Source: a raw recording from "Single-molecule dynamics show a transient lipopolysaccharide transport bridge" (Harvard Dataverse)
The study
The authors label one Lpt subunit at a time (LptA, B, C, D or E) in bacteria, inferred to be live Escherichia coli, and record single molecules by TIRF microscopy, which lights only the side of each cell next to the coverslip. Lpt proteins carry LPS from the inner to the outer membrane.

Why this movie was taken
It is one of many recordings, collected to compare spot lifetimes in cells treated with an inhibitor of LpxC (LPS synthesis) and in untreated cells. This one is labelled as treated; compound, dose and duration are unknown. Grey is fluorescently labelled LptB, the cytoplasmic ATPase of the inner-membrane complex (subunit inferred from strain numbers; tag and dye unknown). Single panel, 150 frames, 0.50 s apart, 0 to 74.8 s, the start of a 200 s recording. No stimulus during filming. The view is a spot-rich 30.7 µm crop, 0.080 µm per pixel, lightly smoothed, background-subtracted, with fixed contrast; the brightest objects saturate. No bleach or drift correction. Cell outlines are not shown. Spots can vanish by bleaching, blinking or leaving the lit zone; some may be dye on the glass. Brightness and spot counts cannot be compared between movies.

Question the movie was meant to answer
How long do labelled LptB spots stay visible and in place when LPS synthesis is inhibited, and does this differ from untreated cells?

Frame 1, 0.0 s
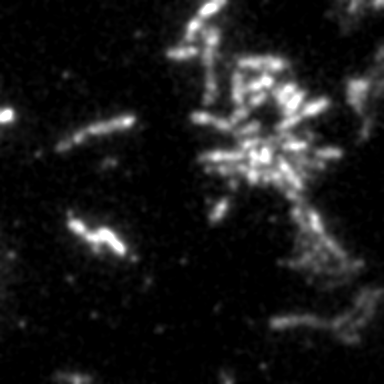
LptB is the ATPase that powers LPS export. In work on E. coli and close relatives, an LptB dimer sits on the cytoplasmic face of the inner membrane under LptF and LptG, and its ATP cycles drive LPS out of that membrane and, via LptC, along a periplasmic bridge of LptA to LptD and LptE in the outer membrane (PMC6744409). LpxC catalyses the first committed step of lipid A synthesis. Blocking it starves the machine of cargo, and in E. coli LptA and LptD are then degraded, which suggests that the bridge comes apart (PMC8727689). The experiment asks whether LptB then stays in place for a shorter or longer time. An LptB held in a bridged complex should be nearly stationary. An unbridged one should drift, and if it moves like other inner-membrane proteins (0.1 to 0.4 µm²/s, PMC4276291) it would travel about half a micrometre between frames and tend to blur rather than form a spot.

At the start, the cells carry so much visible LptB that most molecules overlap. The signal fills rod shapes about 2 to 7 µm long, probably single cells or short chains, many of them packed into a clump. Brighter patches are probably several molecules together. The dimmer half of the isolated long cell is less crowded and shows one small distinct spot. Faint dots away from any rod may be dye on the glass. One frame cannot separate held from mobile LptB.

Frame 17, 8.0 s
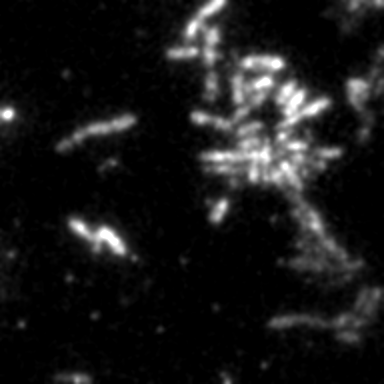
Much of the visible LptB changes place within its cells. The cells themselves hardly shift, but the brighter LptB patches along them rearrange from one sampled moment to the next, 1 to 1.5 s apart. In the middle of the clump, a patch that is strong at the start fades, returns near 4 s and spreads out again. In the isolated long cell, LptB that was brightest at one end becomes more even. Movement of unbridged complexes in the inner membrane would do this, though blinking among overlapping molecules could contribute.

Not every LptB is so restless. In the dimmer half of the isolated long cell, the small spot seen at the start holds its place and brightness to 8 s. It stands above its surroundings by about as much as an off-cell dot, so it may be one held LptB or a very few. Near one pole of the rod at the clump's upper edge, a brighter patch present from the start becomes compact by about 5.5 s and stays to 8 s, probably several held complexes or a local cluster.

Most off-cell dots stay put, which fits dye on the glass and argues against drift. Bleaching has thinned the signal little, so most cells remain too crowded to follow one LptB.

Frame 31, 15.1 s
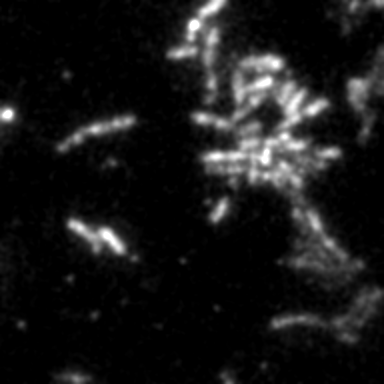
LptB keeps redistributing within nearly stationary cells, but some of it now stays concentrated in one place for seconds. In the chain above the clump, a patch already present at 8 s brightens and tightens into a compact spot by 12.6 s and holds its place to 15.1 s. The neighbouring LptB in the same chain does not thin, so more visible LptB at the site, arriving or unblinking, explains this better than loss around it. The spot is far brighter than the faint off-cell dots, so it is probably several LptB molecules rather than one held complex. In the isolated long cell, LptB likewise gathers at one place near mid-cell from about 10.5 s and is still there at 15.1 s.

The polar patch in the rod at the clump's upper edge stays compact to 15.1 s, about 10 s in all, but molecules could be exchanging within it, so this is not a single-complex lifetime. The small spot in the dim half of the isolated long cell also holds its place.

LptB signal has dimmed slightly in the isolated pair, consistent with gradual bleaching, while the short cell below the clump has not dimmed clearly. Overlap still prevents a reading of how cargo starvation affects most LptB.

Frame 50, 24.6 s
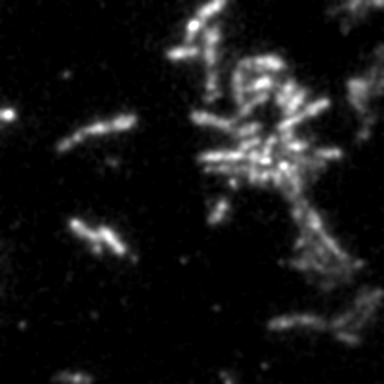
LptB keeps some positions occupied for ten seconds or more while it spreads and regroups around them. The compact spot in the chain above the clump still holds its place at 24.6 s, about 12 s after it tightened. A stable cluster or group of held complexes would do this, but so would a favoured site whose molecules keep exchanging. The polar patch in the rod at the clump's upper edge stays compact to about 19 s. Its peak then moves roughly 0.3 to 0.4 µm away from the pole and broadens by 24.6 s with little loss of brightness, so the LptB there has probably loosened rather than bleached.

The gathering in the isolated long cell lasts about 14 s, bright at 20 s and elongated by 24.6 s. The small spot in that cell's dim half has not moved since the start. Elsewhere, LptB evens out along the rod at the clump's right edge, and a patch in the lower clump condenses into a compact spot by 24.6 s, probably again several molecules.

The short cell below the clump dims by about a tenth, and several off-cell dots vanish while others stay, so bleaching is probably removing dye. Most cells remain too crowded to time single LptB molecules.

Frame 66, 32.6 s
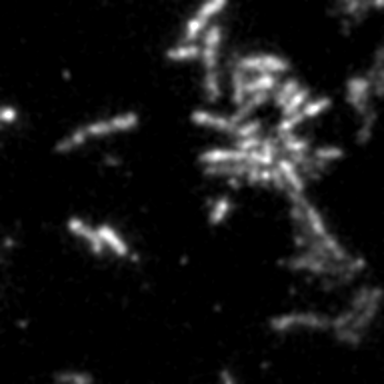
LptB shifts within individual cells over a few seconds, and sites that looked occupied can empty quickly. The compact spot in the lower clump lasts to 26.1 s, then disperses by 27.1 s. LptB next becomes brightest about 1.5 µm away, apparently toward the other end of the same rod, at 29 to 30 s, and spreads along that rod by 32.6 s. That is far for slow drift in so few seconds, so faster molecules stopping at the new place, or loss of one group and unblinking of another, are likelier than one group travelling. In the rod at the clump's right edge, the fairly even LptB regroups into two patches. In the isolated long cell, the mid-cell gathering fades to the level of its surroundings by about 28 s, whereas the small spot in the dim half stays.

The site in the chain above the clump is still occupied about 20 s after it tightened, though a little broader, so held complexes or continual exchange both remain possible.

The short cell below the clump only fluctuates around its dimmed level. A new dot appears on the glass at about 31.5 s, so labelled material can still land there. Most cells remain too crowded for single-molecule lifetimes, and any effect of cargo starvation is unreadable.

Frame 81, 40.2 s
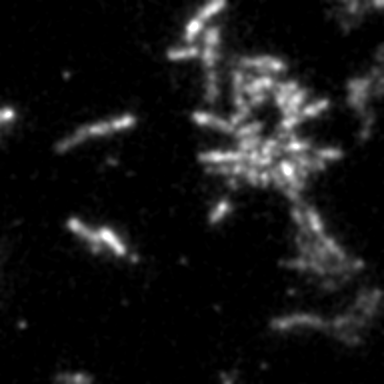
One LptB position now empties in a way that looks like a single molecule. In the dim half of the isolated long cell, the small spot that had held its place and brightness since the start vanishes at about 39 s, within one to two seconds. The loss is a point-like spot about as bright as one off-cell dot, so it is probably one labelled LptB, or a dimer's worth, held for at least 39 s. Bleaching, release or leaving the lit zone could each have ended it, so its true dwell may be longer. At the cell's other end, LptB becomes brighter again.

In the crowded cells, LptB gathers and disperses within seconds. In the lower-clump rod the signal is still elongated at 36.1 s, gathers near the rod's inner end at 37.7 s, loosens at 39.2 s and is compact and very bright by 40.2 s. Molecules briefly caught at a shared site, chance meetings or unblinking could do this.

The site in the chain above the clump is still bright about 28 s after it tightened, which favours a persistent site, though not necessarily the same molecules. One off-cell dot disappears while others persist, fitting loss of individual dyes. One such spot cannot show an effect of LpxC inhibition.

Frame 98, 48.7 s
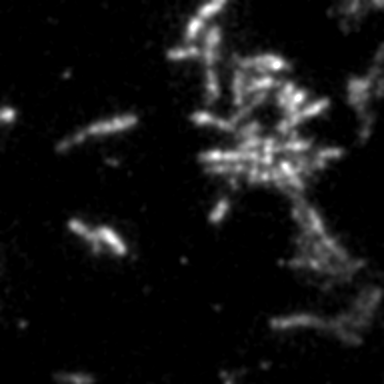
LptB in the lower-clump rod leaves its tight gathering almost at once. Compact at 40.2 s, the signal extends along the rod by 41.7 s, then alternates between even spread and weighting toward the inner end through 48.7 s. Complexes exploring the inner membrane, with brief retention or chance overlap near that end, would do this; blinking remains possible. The repeated return to the inner end gives some support to a favoured region.

In the isolated long cell, a spot reappears where the long-held one was lost, but only from about 42 to 44 s. The same dye recovering from a dark state, or another LptB stopping there, would look alike.

The site in the chain above the clump is still occupied about 36 s after it tightened, but weakens near 46 to 47 s and is somewhat elongated at 48.7 s, which fits a group that loosens or exchanges members. Near the pole of the rod at the clump's upper edge, LptB gathers again from about 46 s into a compact spot by 48.7 s, roughly where the earlier patch sat.

Several off-cell dots vanish, including the one that had landed about 13 s before, while others persist. Most cells stay too crowded to time single LptB molecules.

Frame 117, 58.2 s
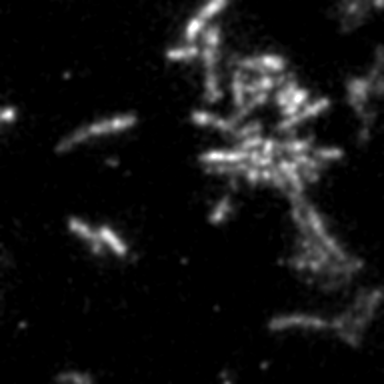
LptB leaves one end of the short cell below the clump. Its end facing the clump had stayed brightest since about 20 s, then loses nearly half its signal between about 49.5 and 53 s and is still dim at 58.2 s, while the far end is unchanged. The loss amounts to only one or two dots' worth of dye, so one or two held LptB molecules bleached, let go or blinked off. A whole-cell loss of focus would have dimmed both ends.

Near the pole of the clump's upper-edge rod, LptB disperses and gathers again within seconds. The spot compact at 48.7 s spreads along the rod by 50.2 s, re-forms close to the same pole from about 54 s and is still concentrated there, a little broader, at 58.2 s. Repeated return favours a preferred region that complexes enter and leave, though blinking remains possible.

Elsewhere, gathering is briefer. In the rod at the clump's right edge, LptB is compact near the outer end at 51.7 s and more spread by 53.2 s. The lower-clump rod's inner-end gathering flickers, then weakens by 58.2 s. The site in the chain above the clump is bright again about 46 s after it tightened, so its loosening at 48.7 s was not lasting loss.

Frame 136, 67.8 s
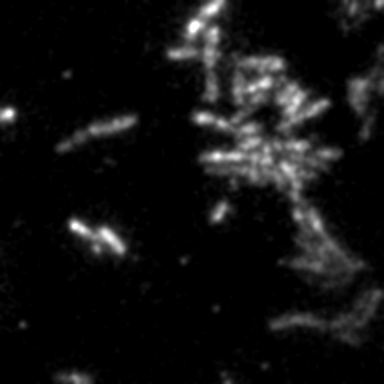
LptB keeps gathering and dispersing within single rods, and the gatherings differ in how long they last. Near the pole of the clump's upper-edge rod, LptB is tightest at 61.2 s, loosens from 63.3 s and is nearly even along the rod by 67.8 s. This episode lasted roughly 10 s, from about 54 s. In a rod projecting from the lower clump toward the isolated cells, LptB is compact and very bright for about 2 s around 59.7 s, then elongated by 61.2 s. In the right-edge rod, it gathers toward the outer end at 63.3 to 64.8 s. Complexes briefly caught together would do this, though blinking among overlapping molecules remains possible.

The chain site above the clump is compact and bright about 55 s after it tightened. It is not unique: the same place in the projecting rod, and the outer end of the rod on the clump's upper left, have also stayed the brightest part of their cells through most of the recording while LptB around them fluctuated. Such sites could hold clustered bridges, or simply lie closer to the glass, and none shows that the same molecules stay there. Crowding still hides most single-LptB lifetimes, and with them any effect of LpxC inhibition.

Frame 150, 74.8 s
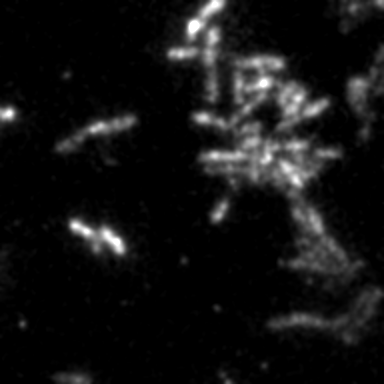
LptB is still moving within single rods at the end of this clip. In a rod on the lower side of the clump, LptB gathers near the inner end at 68.8 to 70.3 s and stretches along the rod by 71.3 s. It then forms two spots about 1.5 µm apart at 72.3 s, and by 74.8 s it is weighted toward the outer end. Taken over the whole clip, local rises in LptB spread outward during the next 2 s or so, which fixed, blinking molecules would not do. The average spread is near 0.01 µm²/s, at least ten times slower than freely diffusing inner-membrane proteins in other work (PMC4276291). Faster LptB would blur between frames, so the visible part is mostly slow or partly held.

In the upper clump, beside the upper-edge rod, an elongated LptB patch condenses over several seconds into a compact spot by 74.8 s. In the short cell, some LptB returns from about 68 s to the end that had dimmed, recovering less than half of the loss there. The chain site is still bright about 62 s after it tightened, with or without molecular exchange.

Cell signal has fallen by only about a quarter, too little to time single molecules in crowded cells. Judging cargo starvation would need sparser signal and untreated cells.

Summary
In other work, the LptB ATPase under LptF and LptG drives LPS out of the inner membrane and along an LptC–LptA bridge to LptD and LptE (PMC6744409). Blocking LpxC removes the cargo and leads to loss of LptA and LptD, as if bridges come apart (PMC8727689). A bridged LptB should be nearly stationary, whereas an unbridged one should drift.

LptB filled nearly stationary rods throughout, mostly too densely to separate molecules, yet it redistributed within seconds. In a lower-clump rod it was compact at 40.2 s and extended by 41.7 s. Near the pole of the clump's upper-edge rod, it gathered from about 5.5 to 19 s, again at 48.7 s, and from about 54 s, before becoming nearly even by 67.8 s. Local rises spread at about 0.01 µm²/s on average, so some LptB really moves, but at least ten times more slowly than freely diffusing inner-membrane proteins (PMC4276291). Several sites stayed bright for the whole clip, including one in the chain above the clump. In the isolated long cell, one spot held still from 0 s and vanished at about 39 s. Cell signal fell by about a quarter.

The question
The movie answers little of the question. One probable single LptB, or dimer, can be timed: the spot in the dim half of the isolated long cell stayed at least 39 s, already present when filming began (0.0, 32.6 and 40.2 s). It ended by bleaching, release or leaving the lit zone, and a spot was back there briefly at 42 to 44 s. Elsewhere only site occupancy by groups can be timed: about 1 to 14 s for most gatherings, and at least 62 s for the chain site after it tightened (15.1, 40.2, 58.2 and 74.8 s). Members may exchange or bleach, so these are not binding times.

In two untreated recordings, LptB forms more discrete spots. Its fluctuations are about two to three times larger relative to the mean, and spread more slowly (about 0.003 to 0.004 µm²/s, against 0.006 to 0.012 in four treated recordings). They fade equally fast, to half within about a second. This is compatible with fewer held complexes after LpxC inhibition, but labelling density may differ, recordings are few, and the measure misses molecules held for tens of seconds. It does not establish a lifetime difference.

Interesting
1. LptB occupies the chain site, a place in the projecting rod and the outer end of the upper-left rod for the whole clip while LptB around them fluctuates. These could be clustered bridges, favoured sites with exchanging members, or cell parts closer to the glass. I am confident that they persist, but not why. A membrane marker would test the geometry, and bleaching only the spot would test exchange.

2. LptB repeatedly gathers near the same pole of the upper-edge rod (15.1 and 58.2 s; nearly even at 74.8 s). This may be brief retention by partners or membrane curvature, or chance overlap and blinking. My confidence is moderate in the recurrence and low in the cause. Sparse labelling with tracking, compared with fixed cells, would separate movement from blinking.

3. In the short cell below the clump, the end facing the clump loses one or two dots' worth of LptB between about 49.5 and 53 s and regains less than half of the loss from about 68 s (48.7, 58.2 and 74.8 s). The whole cell barely recovers. A new LptB may have been captured there, or a dye may have left a dark state. My confidence in capture is low. Comparing such returns in live and fixed cells would test it.

